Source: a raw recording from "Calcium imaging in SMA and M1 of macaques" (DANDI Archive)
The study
The authors express the calcium indicator GCaMP6f by AAV, mainly in projection neurons, in deep layers of the supplementary motor area (SMA) or primary motor cortex (M1) of rhesus macaques. They image through an implanted gradient-index lens with a head-mounted one-photon miniscope while the awake animal rests or reaches to touchscreen targets for reward.

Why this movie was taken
It is one of many recordings collected to compare activity between rest and reaching. Here: SMA of male macaque U, 4 years old, in a reaching-task session; reach times are not in the file. GCaMP6f brightens as calcium rises with firing. Left: raw fluorescence, mostly out-of-focus glow. Right: same field, dF/F with diffuse background removed, above each pixel's 25th percentile in the clip, from 0 (black) to +1.7% (white); active neurons appear as bright spots, fine speckle is noise, and tissue movement can outline vessels or steady spots. The 150 frames cover 0 to 29.8 s, about 0.2 s apart, two raw frames averaged each, pixels binned 4x4. The excerpt was placed around one randomly chosen event from the authors' table. Motion and bleaching are uncorrected; scale is not recorded; the view may be rotated or mirrored.

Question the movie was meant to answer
Which SMA neurons, if any, show calcium changes during a reaching session, when, and how are they related in time?

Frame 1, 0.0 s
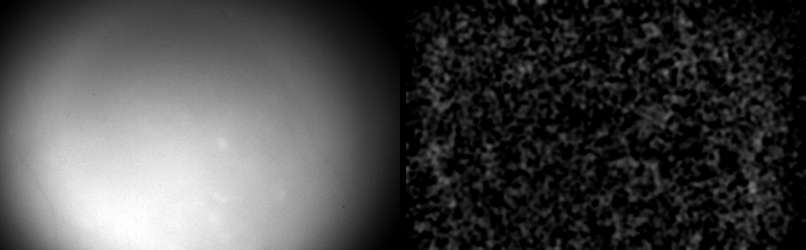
The supplementary motor area helps prepare, sequence and start voluntary movements. Its deep-layer projection neurons, the main GCaMP6f-expressing cells here, send output to the striatum, brainstem and spinal cord, and also to other motor areas. When such a neuron fires, voltage-gated channels admit calcium, which binds the indicator's calmodulin domain and raises its fluorescence; pumps and exchangers then clear the calcium. In other preparations GCaMP6f signals rise within tens to hundreds of milliseconds and decay over several hundred milliseconds or longer after bursts, so each transient is a smoothed report of firing. The recording asks which neurons become active during a reaching session and whether they do so together, although without reach times no transient can be tied to a movement.

At the start, no neuron shows a convincing calcium transient: dF/F is mostly fine speckle, and the weak elongated patches near one side of the field could be slight activity, tissue motion or noise. A few compact spots stand out from the raw glow, probably labelled cell bodies with high resting fluorescence or strong expression, yet they have no clear dF/F counterpart. The visible population is therefore near baseline, though sparse firing could go undetected beneath this out-of-focus neuropil and deeper-cell fluorescence.

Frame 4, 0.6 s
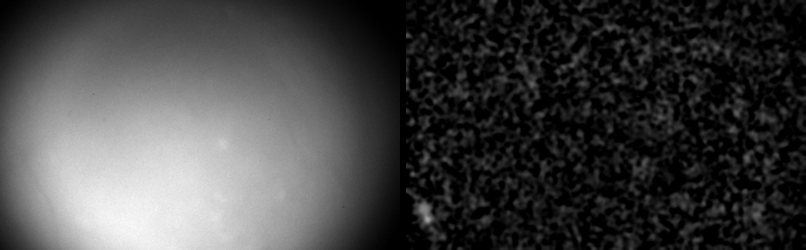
One small patch of tissue at the edge of the field is probably starting a calcium transient. It is at noise level at 0.2 s, emerges by 0.4 s and is brighter and more compact at 0.6 s, while most of the population stays near baseline. A rise building over two or more successive samples fits GCaMP6f reporting a short run of spikes, as calcium entry outpaces removal and the indicator accumulates bound calcium. The patch is slightly elongated with a brighter end, so it could be one soma with a proximal dendrite or two neighbouring cells; the resolution does not separate these.

Tissue movement is a weaker explanation, although the patch lies where background fluorescence falls steeply: the resting spots and nearby vessels hold their position and sharpness as it brightens. A slow decay in place would further favour firing. Fainter spots elsewhere at 0.4 s are gone by 0.6 s, so they give no good evidence of co-activation.

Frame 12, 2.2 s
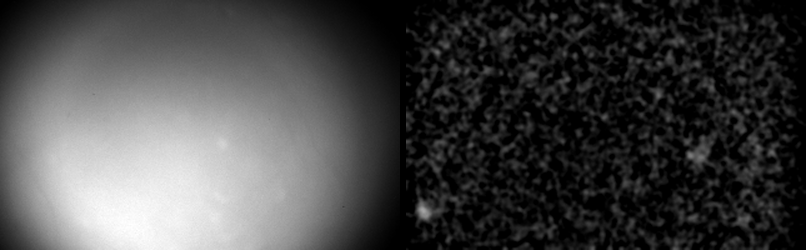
The edge cell has probably gone through most of a calcium transient. Its GCaMP6f signal keeps climbing after 0.6 s, is brightest around 1.0 to 1.4 s, then weakens in the same place through 2.2 s without reaching baseline. A rise of nearly a second is longer than one spike would be expected to produce, so the neuron probably fired a train, with pumps and exchangers lowering calcium once firing slowed. The rounded bright core at the peak fits a soma better than a dendrite. This rise and fall in place, while the vessels and resting spots stay still, favours firing over tissue movement.

As it fades, a second patch across the field starts to brighten, barely above noise at 2.0 s and clearer, broader and more diffuse at 2.2 s. It may be a deeper, out-of-focus neuron beginning to fire. It lies beside a dark vessel, however, and appears as the raw glow rises by several percent, so shared neuropil activity or a change in blood flow could contribute. If it is a neuron, its onset trails the first by over a second, which speaks against a shared onset; one pair cannot show a sequence.

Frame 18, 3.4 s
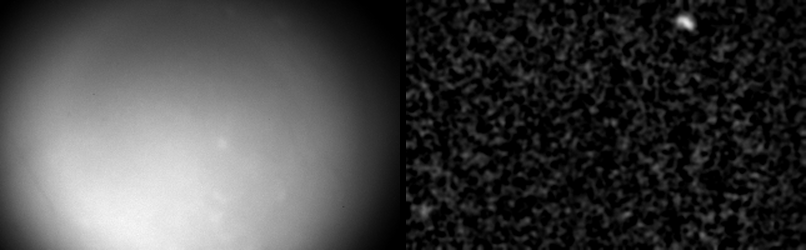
A third neuron, near a different edge of the field, is now probably firing. Its GCaMP6f signal is barely above noise at 2.8 s, clear at 3.0 s and brighter in each later sample to 3.4 s, so calcium entry is probably still outpacing clearance, as in a spike train. It is compact and brighter than either earlier patch is in this interval, which suggests a soma closer to focus or stronger firing. Its slight elongation could be a proximal dendrite.

The second patch stays diffuse and weak through 2.6 s, fades, and is nearly lost in noise by 3.4 s, as in a small transient from an out-of-focus cell, although the raw glow dims over the same second and so does not separate this from a neuropil or blood-flow signal. The first cell still holds roughly a quarter to a third of its peak signal, so its calcium is being cleared slowly or topped up by occasional spikes. The three sites have risen at different times with overlapping tails, favouring staggered activity over a shared onset. Movement does not explain the third site, since the vessels and resting spots stay still while one spot steadily brightens.

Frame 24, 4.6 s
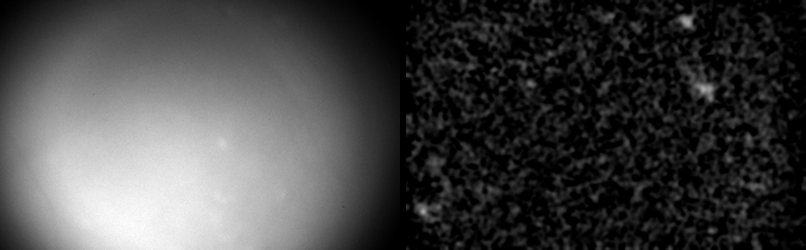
A fourth neuron is probably starting to fire as the third recovers. The new site, a short distance inward from the third cell, is barely above noise at 4.2 s, a diffuse patch at 4.4 s and brighter with a more distinct core at 4.6 s, as expected if a spike train brings in calcium faster than it is cleared. Its ragged outline suggests a soma slightly out of focus, perhaps with dendrites or a neighbour.

The third cell stays bright to about 3.6 to 3.8 s, then dims in place without reaching baseline, consistent with firing slowing and slow calcium clearance. Its onset precedes the fourth's by over a second, extending the staggered pattern; that does not show one drives the other.

From about 4.2 s the raw glow recovers and the tissue beyond the new site, crossed by vessels, brightens weakly and broadly. Shared neuropil activity or a blood-flow change could explain this and might add to the new signal. The resting spots and vessels stay in place and in focus, and the larger glow rise near 2.2 s left the fourth site dark, so firing remains the better explanation. The first cell's site, never fully recovered, flickers and stands out again at 4.6 s, possibly from a few added spikes.

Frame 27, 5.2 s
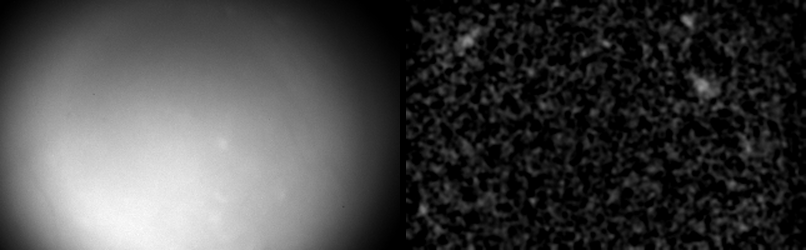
The fourth neuron has probably reached the peak of its calcium transient. Its GCaMP6f signal forms a brighter, fuller core at 4.8 to 5.0 s and is slightly weaker and more diffuse by 5.2 s, as expected if calcium entry has slowed to about the rate of clearance. The signal stays in place, and the resting spots and vessels show no matching shift or blur, which favours firing over a focus change, though the full decay has yet to appear. The third cell remains dim but above baseline, so calcium is being cleared slowly or occasional spikes are topping it up.

On the far side of the field from this pair, another site appears at 5.2 s, with at most a faint diffuse hint at 5.0 s. Its broad, elongated shape could be a slightly out-of-focus soma with a dendrite, but one clear sample cannot establish a transient. If it is firing, its onset comes while the fourth cell is still active, so the responses overlap without starting together.

The first cell's site fades again after its brief brightening at 4.6 s, which at most reflects a few spikes added to a slow decay.

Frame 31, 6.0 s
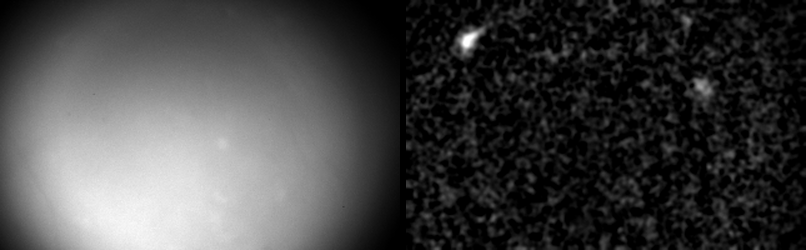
The site that appeared at 5.2 s is now convincingly a fifth active neuron, with the strongest calcium transient so far. Its GCaMP6f signal brightens in every sample from 5.2 to 6.0 s, and the diffuse patch resolves into a compact core tapering to one side. This climb over at least 0.8 s suggests sustained or accelerating firing, with calcium entering faster than pumps and exchangers remove it. The core is probably a soma and the taper a proximal dendrite, perhaps the apical one if this is a pyramidal cell, though an overlapping neighbour remains possible. The core reaches the top of the display range, so its peak cannot be judged there. The resting spots barely change, making a focus shift an unlikely cause.

The fourth cell eases only slightly from its peak and then holds, even recovering a little by 6.0 s, which suggests continued firing rather than simple clearance. The third has fallen to roughly a third of its peak and is still fading. The fifth neuron thus rises while the fourth stays active and the third recovers, again overlapping without a shared onset.

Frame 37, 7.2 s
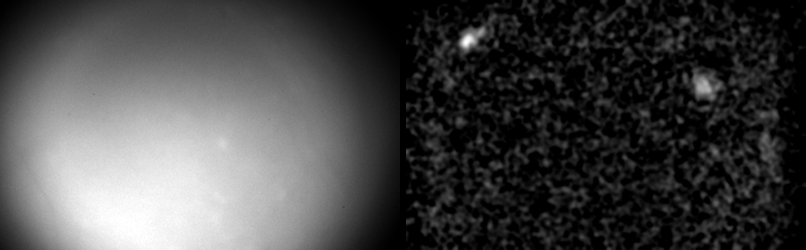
The fourth neuron is probably firing again before clearing the calcium from its first transient. Its GCaMP6f signal falls to about half its first peak by 6.6 s, the decay needed to support the first event, then turns upward at the same site at 6.8 s and is brighter and fuller than before by 7.2 s. Calcium clearance alone cannot reverse a decay, so a second spike train is the likeliest cause, roughly 2.5 s after the first onset. As before, the raw glow rises and diffuse brightening appears toward the nearby edge by 7.2 s, so shared neuropil input could contribute. A focus shift is less likely, because the resting spots and vessels keep their position and sharpness.

The fifth neuron passes its peak around 6.0 to 6.2 s and declines slowly in place, keeping about three quarters of its signal at 7.2 s, probably because its firing has slowed and clearance now exceeds entry. The third cell is nearly lost in noise. The fourth thus reactivates during the fifth's decline: their activity overlaps, but their rises are offset, with no evidence that either drives the other.

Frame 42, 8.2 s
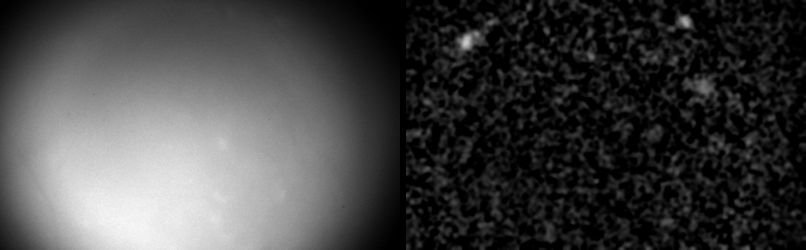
The fourth neuron is probably winding down its second bout of firing. Its GCaMP6f signal holds near its peak to about 7.8 s, then dims in place to a diffuse patch by 8.2 s, as expected once pumps and exchangers outpace calcium entry. The decay supports a second transient. Both brightenings coincided with a rise in raw glow, so shared neuropil input may have added to the signal, but the resting spots and vessels stayed still and equally sharp throughout, which makes a focus change an unlikely cause.

The fifth neuron declines more slowly and stays clearly above baseline, so occasional spikes may be topping up its calcium. Its taper briefly extends as a thin line at 7.4 s, strengthening the dendrite reading.

At 8.2 s a compact spot appears at the third neuron's site, with only a faint hint at 8.0 s. The third neuron is probably reactivating, though one clear sample is not yet a transient.

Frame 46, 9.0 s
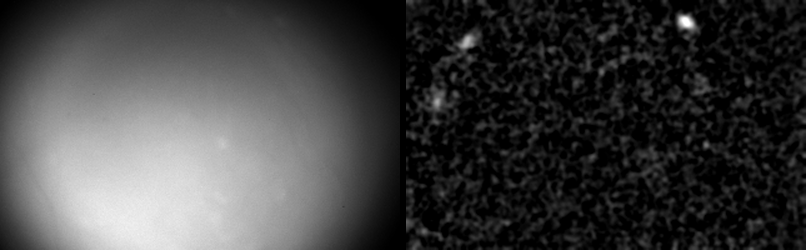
The compact spot that appeared at 8.2 s is now convincingly the third neuron firing again, in the same place as its first bout. Its GCaMP6f signal brightens from 8.2 to 9.0 s, ending with a core at the top of the display range. Calcium entry has therefore outpaced clearance for about 0.8 s, as expected during a sustained spike train. The resting spots and vessels do not shift or sharpen, so changing focus is an unlikely cause. Two cells stacked in depth could not be told apart here, but one recurring neuron is the simpler reading.

The fourth cell has fallen to less than half of its second peak and lingers weakly above noise, while the fifth dims slowly but is still well above baseline.

On the fifth cell's side, another patch is faint at 8.6 s and clearer at 8.8 to 9.0 s. It may be a weaker or out-of-focus neuron starting to fire, though its decay is needed to confirm this. Its onset trails the bright cell's by about 0.4 s, closer than most earlier offsets, but one near-coincidence does not show coupling.

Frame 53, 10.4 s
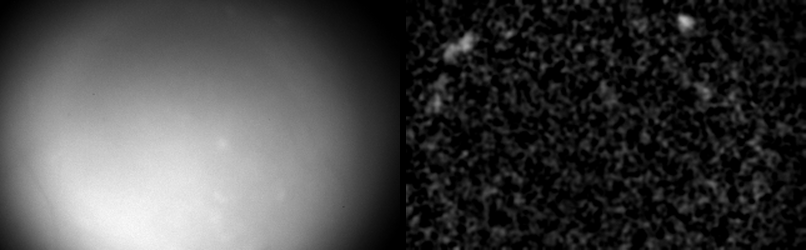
The third cell has probably passed from sustained firing into recovery. Its GCaMP6f signal stays strong to about 9.6 s, then dims in place through 10.4 s, completing the evidence for a real transient. The slow fall, with signal still well above baseline, fits gradual calcium clearance, perhaps slowed by occasional spikes.

On the opposite side of the field, the fifth cell stays compact through 9.6 s, then by 10.0 s gains a second lobe that persists to 10.4 s. A neighbouring neuron starting to fire is a likely cause, although calcium entering a process of the same cell could look similar, since the lobe lies in line with the earlier taper but on the other side of the soma. The resting spots stay equally sharp over these frames, so a focus change is not a good explanation. The other site on that side weakens without a matching rise, which argues against a shared new burst.

The fourth cell flickers weakly above noise, most visibly at 9.6 s, without building into a clear third transient. Low-rate firing or neuropil could explain this.

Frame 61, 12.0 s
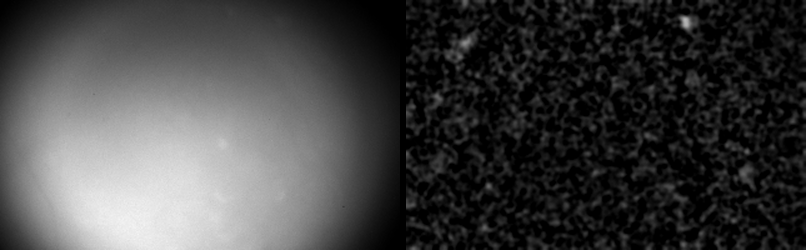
The third neuron has probably fired again before clearing the calcium from its last burst. Its GCaMP6f signal jumps within one 0.2 s sample at 10.6 s, stays strong and compact through about 11.4 s while slowly declining, and is dimmer by 11.8 to 12.0 s without reaching baseline. Clearance alone cannot produce this rebound, so renewed spikes, probably a brief dense burst, refilled a partly recovered calcium pool. The resting spots and raw glow change little, so a focus shift is a weaker explanation.

Across the field, the two-lobed site fades slowly in both lobes, with no matching rebound, so the third cell's renewed firing does not look shared. The similar fading leaves open whether the lobes are two neurons or a soma and dendrite. The other site on that side flickers, then is nearly lost in noise. The fourth cell's weak signal also disappears, without a third transient.

Faint streaks beyond the fourth cell at 11.6, 11.8 and 12.0 s lie along a dark vessel in the raw glow, each farther along it than the last. They probably reflect blood moving through the vessel, such as a stretch with fewer red cells, rather than another active neuron.

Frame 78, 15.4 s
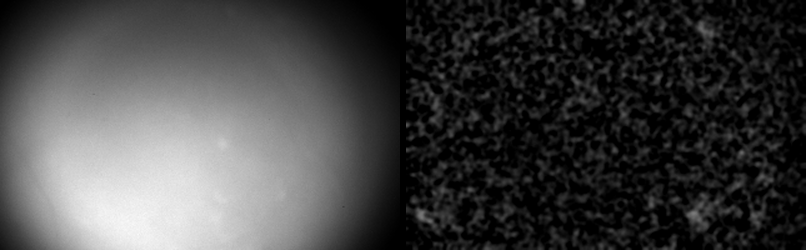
The population first returns largely to baseline, with calcium clearance exceeding entry in the cells that dominated earlier, and then three separate sites brighten almost together. The third neuron's GCaMP6f signal shrinks in place at 12.6 s, is weak at 13.2 to 14.2 s and is lost in noise by 14.8 s. This decay without another rebound suggests its firing has stopped or become too sparse to detect. Across the field, both lobes of the paired site fade over roughly the first second, still without separating two neurons from a soma and dendrite. A weak patch at the edge beyond them lasts from about 13.0 to 13.6 s, too uncertain to call a response.

At 15.0 to 15.2 s, signals rise within about one sample of each other close beside the third cell, at a new site near the opposite edge, and at the first cell's corner. The first of these is distinct from the third cell. The raw glow rises only slightly and the resting spots and vessels do not shift or blur, so a focus change is unlikely; neurons recruited together, or shared neuropil input, are the better readings. Sustained rises and decays in place are needed to decide.

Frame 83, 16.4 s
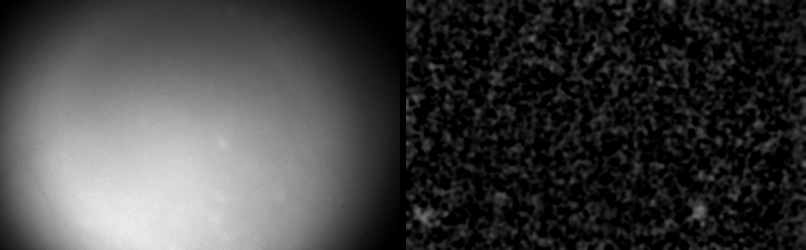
A neuron near the edge opposite the third cell has probably fired a short burst. Its GCaMP6f signal condenses from the diffuse patch at 15.4 s into a compact core that peaks at 15.6 to 15.8 s, then weakens in place to about two thirds by 16.4 s. This site lies well away from the third and fourth cells and was silent before, so it is a newly active neuron. The early decay suggests a brief train, with clearance soon exceeding calcium entry.

The first cell's corner also stays active, brightest around 15.8 s and flickering without a decay by 16.4 s. It lies within a fraction of a cell width of the first transient, so the first neuron is probably firing again, weakly, though an overlapping neighbour is possible. The patch beside the third cell is the briefest of the three and sinks into noise by about 16.0 s.

The near-simultaneous brightening therefore leaves two sites with sustained signals and a third that was too short and weak to be sure of. Their onsets fall within about one sample, unlike the earlier staggered rises. Shared input could do this, but so could chance in a population this active.

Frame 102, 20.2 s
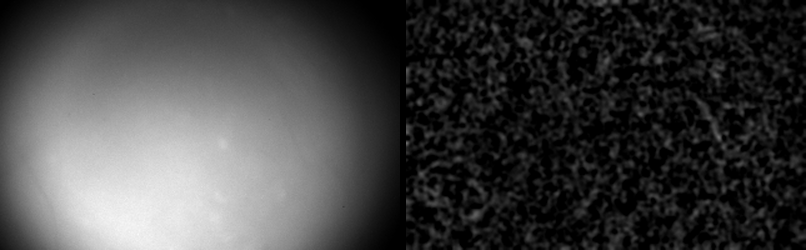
The visible population returns to near baseline, with no neuron showing a strong new calcium transient. The neuron that peaked at 15.6 to 15.8 s is dim at 17.0 s and close to noise by about 17.6 s, completing the decay expected when firing stops and calcium clearance continues. The first cell's corner holds its level to 17.0 s, about two seconds after its onset, then fades over roughly the next second and a half. Because the two decay at different times and the resting spots stay equally sharp, a shared focus change does not explain them, which strengthens the case for two separate neurons.

A faint patch at 18.4 s does not persist. Another, on the fifth cell's side but distinct from it, stays in one place from about 19.4 to 20.0 s, which could be a small response in an out-of-focus cell. At 20.2 s a thin, slanting line appears, lying along a dark vessel in the raw glow. With no soma lighting up beside it, a change in the blood within that vessel is likelier than calcium in a dendrite. Sparse spiking may continue below detection.

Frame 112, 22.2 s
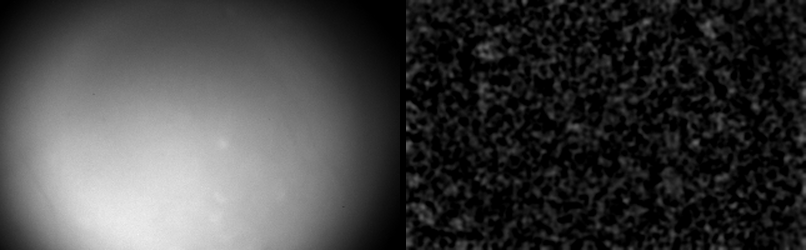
One neuron near an edge of the field has probably fired a short burst, ending the quiet period. It lies close beside the third cell, at the site that brightened briefly at 15.0 to 15.8 s, so it is probably the same neuron responding more strongly. Its GCaMP6f signal is no more than a faint hint at 20.2 s, clear at 20.4 s and brightest at 20.6 to 20.8 s, then fades in place, still above baseline at 22.2 s. A rapid rise followed by a slower decay fits brief calcium entry and then clearance, with fewer spikes than the longer trains seen earlier. Its elongation could include a proximal dendrite.

The slanting line of 20.2 s was not a fixed structure lighting up: a patch lies farther along the same dark vessel at 20.4 s, another farther at 20.6 s and another farther still at 20.8 s, and it is gone by 21.2 s. Such travel along a vessel without a lingering tail argues against dendritic calcium and fits blood flow, for example a stretch carrying fewer light-absorbing red cells.

The first cell's corner brightens weakly again, peaking at 21.8 s and fading by 22.2 s, possibly a third, smaller response. At 22.2 s another faint patch appears, where the weak response of 19.4 to 20.0 s was seen.

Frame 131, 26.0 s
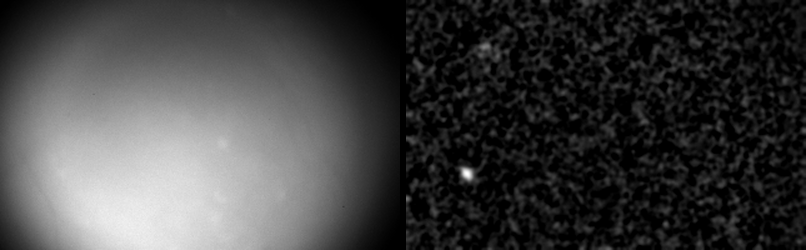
Two neurons have probably fired in overlapping but staggered bouts. The first, broad and ragged as if slightly out of focus, was only a faint patch at 22.2 s. Its GCaMP6f signal is clear by 22.4 to 22.8 s, strongest around 23.0 to 23.4 s, then weakens in place to a little over a third of its peak by 26.0 s. A rise of about a second and a decay of over two fit a spike train followed by slow calcium clearance, perhaps prolonged by scattered spikes; a partial rebound near 25.0 to 25.4 s supports some continued firing.

As it recovers, the second neuron shows a faint hint at 24.0 s, is bright by 24.8 s and reaches the top of the display range by 26.0 s. This sustained climb suggests continued firing, and its small, sharp core suggests a soma closer to focus. It brightens while the first dims, and the resting spots and vessels stay still and equally sharp, so a shared focus change is an unlikely cause.

A weaker patch near the second cell lasts about a second, from 23.6 to 24.4 s, over a faint resting spot in the raw glow. It may be a small response in a labelled cell, though it is too weak to be sure.

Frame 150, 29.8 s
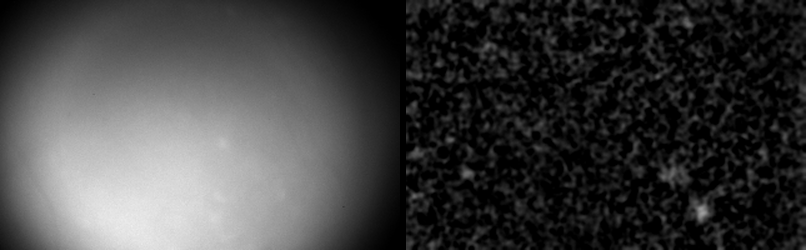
The sharp-cored neuron has probably stopped its sustained firing and is recovering, while activity passes to other sites. Its GCaMP6f signal is at the top of the display range, but the raw fluorescence of the cell still creeps upward to about 27.4 s before falling from about 28.0 s to around a third of its peak by 29.8 s. This slow climb over more than three seconds fits a prolonged spike train in which calcium entry slightly exceeded clearance.

As that train ends, the third neuron fires again. The signal returns at its site at about 27.8 s, is clear at 28.0 s, peaks at 28.2 to 28.4 s and is weak but still present at 29.8 s, probably a shorter burst than its earlier ones. Weak, diffuse patches elsewhere around 27.2 s could be out-of-focus cells or neuropil. As both neurons decline, the site that peaked at 15.6 to 15.8 s brightens again, faint at 29.2 s and stronger at 29.8 s, with a diffuse patch beside it. One or two neurons may be starting to fire, but the recording ends before a decay can confirm it.

Across the clip, SMA activity is sparse and mostly staggered, with overlapping tails, repeated bouts in several cells and one group of near-simultaneous onsets at 15.0 to 15.2 s. Without reach times, neither movement coding nor a fixed sequence can be inferred.

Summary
SMA projection neurons help prepare and sequence movement. When they fire, calcium enters faster than it is cleared and GCaMP6f brightens; the signal falls once clearance dominates. After a near-baseline start, an edge neuron probably peaked at 1.0 to 1.4 s, followed by a weak, diffuse site near 2.2 s that could instead be neuropil or blood flow. The third neuron rose at 3.0 s, fired again from 8.2 s, rebounded at 10.6 s and fired a shorter bout from 27.8 s. The fourth, a short distance inward, rose at about 4.4 s and again at 6.8 s. A fifth, across the field, climbed from 5.2 s, and a weaker site on its side from 8.4 to 8.6 s. Activity faded by 14.8 s.

At 15.0 to 15.2 s three separate sites brightened almost together: one opposite the third cell, one beside it, and the first cell's corner. A quiet spell followed from about 18.5 s, then the site beside the third cell fired at 20.4 s, another from 22.2 s and a sharp-cored neuron from 24.0 s, which climbed slowly to about 27.4 s.

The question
The movie answers partly. Several SMA neurons show probable calcium transients, at least seven of them clear. The third, fifth and sharp-cored neurons are the strongest; all reach the top of the display range. Onsets are mostly offset by about 0.4 s to several seconds while decays overlap, so activity looks sparse and largely staggered, with the one near-synchronous group at 15.0 to 15.2 s as the exception. Movement explains little of this, because vessels and resting spots shift by only a small fraction of a cell width and stay equally sharp. Weak, diffuse sites remain uncertain. Without reach times, movement coding, a fixed sequence and coupling cannot be judged. In a rest recording from the same animal and field, the third neuron, the sharp-cored neuron, the 22.2 s site and the first cell's site are also active, so activity at these sites is not confined to the reaching task.

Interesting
1. *Individual neurons fire in repeated bouts.* The third cell reactivates after about 5 s, rebounds near 10.6 s and returns after about 17 s; the site at 15.6 s brightens again at 29.8 s, and the site beside the third cell at 15.2 s returns at 20.4 s. This could reflect repeated reaches, or ongoing activity unrelated to them. I am confident of recurrence in the third cell and less sure of its cause. Test: align many bouts to reaches and rest.

2. *Bright resting cells stay quiet.* The brightest compact spots in the raw glow never rise clearly above noise in this clip, whereas a fainter one shows a weak response near 24 s. They could be silent neurons, overexpressing cells with altered calcium handling, or non-neuronal autofluorescence. I am fairly sure of the mismatch. Test: longer recordings, then histology for GCaMP6f and cell type.

3. *Bright streaks travel along a vessel.* At 11.6 to 12.0 s and 20.2 to 20.8 s, short streaks step along one dark vessel and leave no tail, which fits blood flow, perhaps stretches with fewer light-absorbing red cells, better than dendritic calcium. I am fairly sure they follow the vessel and less sure of the cause. Test: faster imaging with a labelled plasma marker.

4. *The fourth cell's two rises coincide with a brighter glow.* Shared neuropil input might recruit this neuron. A glow rise at least as large near 2.2 s left it dark, and focus did not change, so the link may be chance. I have low confidence. Test: local neuropil subtraction and a calcium-independent reference signal, repeated across many events.

